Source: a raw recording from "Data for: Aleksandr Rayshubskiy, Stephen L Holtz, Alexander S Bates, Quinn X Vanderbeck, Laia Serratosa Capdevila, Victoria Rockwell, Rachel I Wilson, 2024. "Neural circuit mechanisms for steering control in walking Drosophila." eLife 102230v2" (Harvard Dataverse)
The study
The paper concerns neural circuits that control steering in walking Drosophila. This part of the deposit holds 177 two-photon trials of the central complex, from four experimental and four control flies. File labels suggest GCaMP6f in E-PG compass neurons and pump puffs (presumably ATP) meant to activate P-EN1 neurons through the channel P2X2.

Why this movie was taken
It is one trial of the collection, control fly 01, trial 19, inferred to carry P2X2 without the P-EN1 driver. The fly is alive, inferred tethered on a ball; walking is not shown. Top: green is inferred GCaMP6f, magenta the red detector (source unknown). Bottom: green dF/F of the same field, black-red-yellow-white for 0 to 1.5, relative to each pixel's 20th percentile. There are 250 frames, 0.2421 s each, over 60.5 s; inferred puffs at 3.5, 9.6, 18.3, 26.2, 38.9, 48.5 and 56.2 s. Substance, dose and site are unrecorded. Each frame averages 3 volumes of 16 planes (nominal 4 µm step), so depths overlap. Images are smoothed and not motion-corrected, so brain movement can change dF/F. The neuropil is not named and may leave the field; orientation and pixel size are unknown.

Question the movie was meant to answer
In a control fly, where and when does the green signal change during the trial, and do any changes relate to the puff times?

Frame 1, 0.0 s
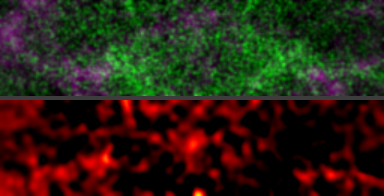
E-PG neurons are the fly's compass cells. In other work, their activity forms a local bump that tracks heading, in a ring in the ellipsoid body and as matching peaks in the two halves of the protocerebral bridge; P-EN neurons, driven by turning, feed back onto E-PGs with an offset and push the bump around as the fly turns [PMC5440168]. The experiment probes that link: ATP should open P2X2 channels in P-EN1 cells and so shift the E-PG bump. This control presumably lacks the P-EN1 driver, so a puff should not excite P-EN1 cells; driverless P2X2 left fly taste neurons silent to ATP in other work [PMC7237442]. Any response would point to fluid pressure, brain movement, leaky P2X2 expression or behaviour.

Now, before the first puff at 3.5 s, the E-PG processes are at rest or only weakly active. Indicator-filled neuropil surrounds a dim centre, with two bright flanks and a fainter upper arc, and runs out of the field below. That fits a tilted ellipsoid-body ring better than the bridge, though the neuropil is not named. In a ring, one bump would be expected. Brightness mixes indicator amount with calcium, so the flanks are not proof of activity. Relative to baseline, the signal is low and patchy, with small rises near the middle, at the lower edge and along one flank. No heading bump can be identified; photon noise could produce much of this pattern.

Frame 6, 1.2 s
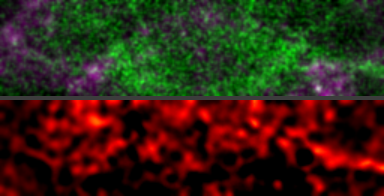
The E-PG processes still show no recognisable heading bump, but one change now outlasts the flicker. From about 0.5 s through 1.2 s, GCaMP6f signal stays raised in a narrow strip along the outer shoulder of one flank and out along the thin strand leaving it. The shoulder is strongest near 1.0 s and weaker by 1.2 s, while the strand stays raised. The other flank has only scattered, shifting spots.

A spontaneous calcium rise in those neurites could do this, since compass cells are active without any puff. Brain movement is probably the better explanation: the strip follows tissue edges, the signal relative to baseline is now higher in the upper part of the field and low beneath it, and the red-channel patch beside the strand changes shape over the same interval. A small shift of the brain, perhaps as the fly moves, would produce all three. Because the first puff is still over 2 s away, this sets a level of background change that any later response must exceed.

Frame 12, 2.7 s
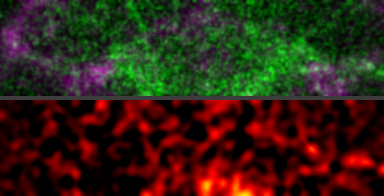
The E-PG processes now show their most localised rise so far, still before the first puff, so no puff caused it. The strip along the shoulder and its strand stays raised through 1.7 s, then falls within about one frame, together with much of the upper field. In that same frame both the indicator-filled tissue and the red-channel tissue jump back, so the brain shifted and this loss need not mean that neurites lost calcium.

Near the middle of the ring's lower arc, signal stays slightly raised at 2.2 and 2.4 s and then climbs clearly by 2.7 s, where the raw GCaMP6f signal also brightens. The tissue barely moves between 2.4 and 2.7 s, so a shift across the cut-off field edge does not readily explain the patch. A spontaneous calcium rise in a few neighbouring compass cells is likelier, perhaps part of a heading bump. One frame of signal is still little to go on, and I would not call it a bump unless it persists or moves along the arc.

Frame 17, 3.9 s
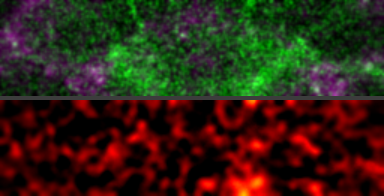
A small group of E-PG processes near the middle of the lower arc now probably carries real calcium activity, because their signal persists. The patch at the lower edge dips at 2.9 s, recovers by 3.2 s and stays raised through 3.9 s, while its centre drifts slightly toward the flank with the strand. The raw GCaMP6f signal there also brightens by 3.9 s. At 3.4 s the patch stays up while the strand is low, so the two do not simply rise and fall together. Some movement remains, since two thin neurites above the arc come in and out of view.

The first puff, at about 3.5 s, does not start this activity, which began nearly a second earlier and keeps the same strength across the puff. At 3.6 s the rise spreads up the inner side of that flank as the tissue shifts briefly, and it has mostly shrunk back by 3.9 s, so movement probably explains the spread. Spontaneous heading-related activity could explain the drift. So far, this fits a control without strong P-EN1 drive.

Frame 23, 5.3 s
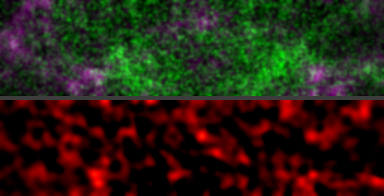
The E-PG processes near the middle of the lower arc lose their raised calcium signal, and no other bump replaces it. The lower-edge patch shrinks from 3.9 s, is a small remnant at 4.1 and 4.4 s, and is essentially gone by 4.6 s. Falling calcium and GCaMP6f decay suit a decline over a few frames. The tissue shifts so as to bring more of that edge into view while the patch fades, so the active processes did not simply slip out of the field. The patch's centre wavers as it fades, so its earlier drift is only weak evidence of a moving heading bump.

The shoulder and its strand brighten at 4.1 s, then flicker and weaken by 5.3 s. This follows the puff by about 0.6 s, but the same strip rose similarly before any puff with the same kind of tissue shift, so recurrent brain movement is the likelier cause. By 5.3 s the neighbouring red-channel patch has changed shape and the thin neurites above the arc have faded as the tissue shifts back. No sustained response to the first puff is visible, as expected without P-EN1 drive.

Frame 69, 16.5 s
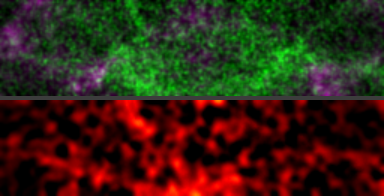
The E-PG processes on the lower arc of the ring go through two signal episodes and start a third, so activity returns to this site about every 4-5 s. The first starts at 7.8-8.0 s on the strand side of the middle, reaches a dF/F of about 0.8 at 8.8 s, and by 9.3 s has spread into the flank opposite the strand. The second starts at about 11.9 s, reaches about 1.1 at 12.2 s, and by 13.1 s is weak and again lies toward that opposite flank. At 16.5 s a broader, dimmer rise begins.

Activity passing through successive compass cells would explain the same path being taken twice, as when a heading bump moves around the ellipsoid body; in the ring one moving peak is enough. Brain shifts do accompany parts of this, such as the start of the 11.9 s rise, and a thin neurite above the arc brightens at 16.5 s. But the first episode climbs while the tissue is nearly still, so movement is not the main cause.

The first episode precedes the 9.6 s puff and is ending as the puff comes. The lower arc then stays quiet for about 2 s, although the brain lurches about half a second after the puff. The next rise, 2.3 s after it, is too late for simple P2X2 drive and fits the spacing already set.

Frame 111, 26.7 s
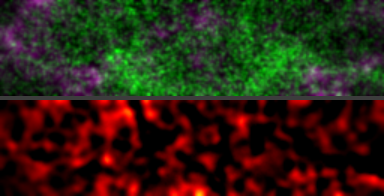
The E-PG processes on the lower arc finish a modest episode, then produce their strongest signal so far, this time arriving from the other direction. The modest one peaks at 16.8 s at a dF/F of about 0.6 and is fading by 17.7 s, before the 18.3 s puff. From 19.0 to 21.2 s a faint, patchy rise occupies the flank opposite the strand. Activity then moves into the middle at 21.6 s and forms a compact patch on the strand side by 22.1 s. The patch fills much of the dF/F range at 22.4 s, edges further toward the strand-side flank by 22.8 s, is a remnant by 23.3 s and is gone by 24.1 s.

Earlier episodes left toward the opposite flank, and this one comes from it, so the sequence of active compass cells probably reversed. A heading bump does this when a fly turns the other way, but turning is not shown. The shoulder and strand rise with the patch while the tissue is nearly still, so here they probably carry calcium too, perhaps in E-PG axons leaving the ring, rather than only brain movement.

The strong rise starts over 3 s after the 18.3 s puff, too late for direct P2X2 drive. The faint flank rise starts about 0.6 s after it, but is no larger than changes at other times. Just after the 26.2 s puff the brain lurches, and by 26.7 s only a small spot has returned.

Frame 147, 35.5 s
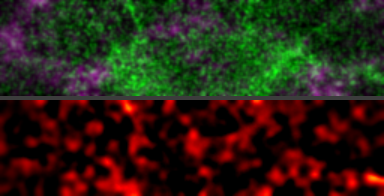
The E-PG processes on the lower arc fire two strong episodes, and in both the activity passes from the strand-side middle into the opposite flank. The first begins at about 27.0 s, reaches the top of the dF/F range by 27.9 s with raw GCaMP6f bright across the lower arc, lies in the opposite flank from 28.7 to 29.4 s, and is gone by 29.6 s. The lower arc is then quiet until 32.3 s. The second is strongest at about 33.0 s, weaker and spread across the middle at 33.5 s, mainly in the opposite flank at 34.0-34.3 s, and faded by 34.7 s.

Successive compass cells becoming active would explain this better than a brain shift. The tissue does jump at 32.8-33.0 s, when the thin neurite above that flank dims, but the rise has already begun and the later handover to the flank happens with little movement. It resembles a heading bump sweeping round part of the ellipsoid body as the fly turns, though turning is not shown.

The first episode starts about 0.7 s after the 26.2 s puff, early enough that a response cannot be excluded from this event alone. It also comes about 5 s after the previous rise, in step with the recurrence seen away from puffs. The second begins 6 s after that puff and ends before the next, so spontaneous activity is the likelier cause of both.

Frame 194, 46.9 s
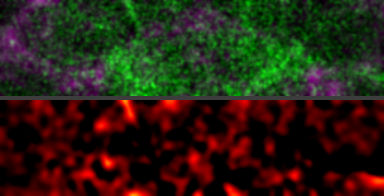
The E-PG processes produce two more strong episodes, and together they show activity travelling both ways along the lower arc. A weak rise at the opposite-flank side of the middle at 37.4-37.7 s moves to the strand side by 37.9-38.2 s. It stays there at the top of the dF/F range until about 39.7 s, while the strand-side shoulder and strand brighten too. At 39.9-40.1 s it returns across the middle and fades in the opposite flank over about the next second. The next episode starts at 43.0 s just on the strand side, saturates by 43.2-43.5 s, spreads across the middle at 44.2 s, lies in the opposite flank at 44.9 s, climbs that flank as it weakens at 45.7 s and is gone by 46.9 s.

A heading bump that moves in, pauses, turns back, and later sweeps past would explain this. The brain lurches during both episodes, near 38.6 and 45.2 s, but the crossings at 37.9, 40 and 44 s happen with the tissue nearly still. Raw GCaMP6f joins the flanks along the lower edge, as part of an ellipsoid-body ring would.

The 38.9 s puff falls in the middle of the first episode, about 1.1 s after it began. The patch neither starts nor jumps then, but leaves about a second later. The second episode starts 4 s after the puff. Neither fits direct puff drive, though a slower effect on the first episode's duration cannot be excluded.

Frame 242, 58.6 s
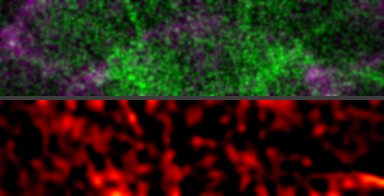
The E-PG processes produce two strong episodes that dwell on the strand side of the middle. A faint rise in the opposite flank at 47.4-47.9 s gives way to a lower-arc rise from 48.1 s. This climbs steeply to the top of the dF/F range by 49.1 s and holds there until about 50 s, with raw GCaMP6f bright up the strand-side flank and the shoulder at its brightest of the trial so far. As it fades, a faint rise at 50.3-50.8 s lies back toward the opposite flank. The lower edge is quiet at 53.9 s; by 54.4 s a compact patch is near the top of the range. It stays on the strand side at 55.2 s, weakens at 55.9 s and is gone by 56.6 s, with no clear crossing.

A heading bump that enters this arc, pauses and turns back could explain the first, and perhaps the second. The shoulder brightens while the tissue is nearly still, so it probably shares the calcium signal.

The first rise begins about half a second before the 48.5 s puff, but its steepest part straddles the puff, so a puff could have added to it without starting it. The second begins 5.5 s after that puff and is fading before the 56.2 s puff. No strong rise follows through 58.6 s, which argues against direct puff drive. At 58.6 s weak rises under the opposite flank and in the strand follow a brain shift and stay within background changes.

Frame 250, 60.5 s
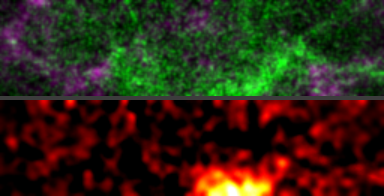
The E-PG processes begin another strong episode, and it is still under way when the trial ends. The lower edge is nearly quiet at 59.3 s, then a patch rises just on the strand side of the middle at 59.5 s and is near the top of the dF/F range by 59.8 s. It shifts slightly toward the strand-side flank by 60.3 s and stays strong at 60.5 s, with raw GCaMP6f brightening up that flank. Calcium is probably building in a few neighbouring compass cells, as if a heading bump were re-entering this arc. Brain movement alone is unlikely, because the rise begins while the tissue is nearly still and then persists through a lurch at about 60.3 s.

This start is about 5 s after the previous one, in keeping with the spacing of the earlier episodes. It comes over 3 s after the 56.2 s puff, too late for direct P2X2 drive, although a slower effect through behaviour cannot be excluded.

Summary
E-PG compass neurons are known to carry a calcium bump that tracks heading, and P-EN neurons push it around as the fly turns [PMC5440168]. Here, E-PG processes on the lower arc of what is probably a tilted ellipsoid-body ring became active twelve times, starting 3.9-6.1 s apart (mean about 5 s). Three rises were modest (2.7-3.9, 8.8 and 16.8 s); the others were stronger (12.2, 22.4, 27.9, 33, 38-40, 43.2, 49, 55 and 60 s). Activity often left across the middle into the flank opposite the strand (near 9, 13, 29, 34, 40 and 45 s). It arrived from that flank near 21-22 and 37-38 s, and stayed on the strand side near 55 s. A single bump moving both ways through part of the ring would probably explain this, although neuropil and turning are unconfirmed.

The brain shifts briefly every few seconds. That probably explains the early shoulder and strand changes, but not the lower-arc episodes, which survive correction for the shift. In strong episodes the shoulder and strand rise with the patch even when the tissue is still, so they probably include E-PG axons.

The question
Largely answered for direct drive. GCaMP6f signal changes chiefly on the lower arc, without consistent puff locking. Rises precede the puffs at 3.5, 9.6, 18.3 and 38.9 s, and one begins about half a second before the 48.5 s puff. Only the 27 s rise starts within a second after a puff, and it fits the existing recurrence. The 9.6, 18.3 and 56.2 s puffs are followed by 2-3 s without a strong lower-arc rise. Changes after puffs are no larger than at shifted times. By contrast, an experimental fly of this collection (fly 17, trial 7), with a similar view, lights up its lower arc within about 1 s after all five puffs. This fits a control without P-EN1 drive. Seven puffs and inferred times still cannot exclude small, occasional or behavioural effects.

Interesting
1. Activity recurs about every 5 s. The fly could be turning back and forth, circling at times, or following a moving visual scene. The recurrence is clear; its cause is not. Rhythmic brain movement is an unlikely cause of the signal, because the shifts are more frequent and explain little of it. Ball and stimulus records would separate the rest.

2. Paths differ: the patch may cross the middle, arrive from the opposite flank, or pause and turn back, as near 38-40 s. I am fairly confident of both directions, less of what happens out of the field. Imaging the whole ring and comparing bump position with heading would test whether these are turns.

3. Episodes are stronger after about 22 s, and the two longest, near 39 and 49 s, overlap puffs. Baseline fluorescence stays nearly steady, so gross focus loss is a poor explanation; arousal, slower turning or a bump resting longer here could contribute. The strengthening is fairly clear; the puff link is a weak guess. Comparing dwell time around real puffs, saline puffs and shuffled times across control flies would test it.

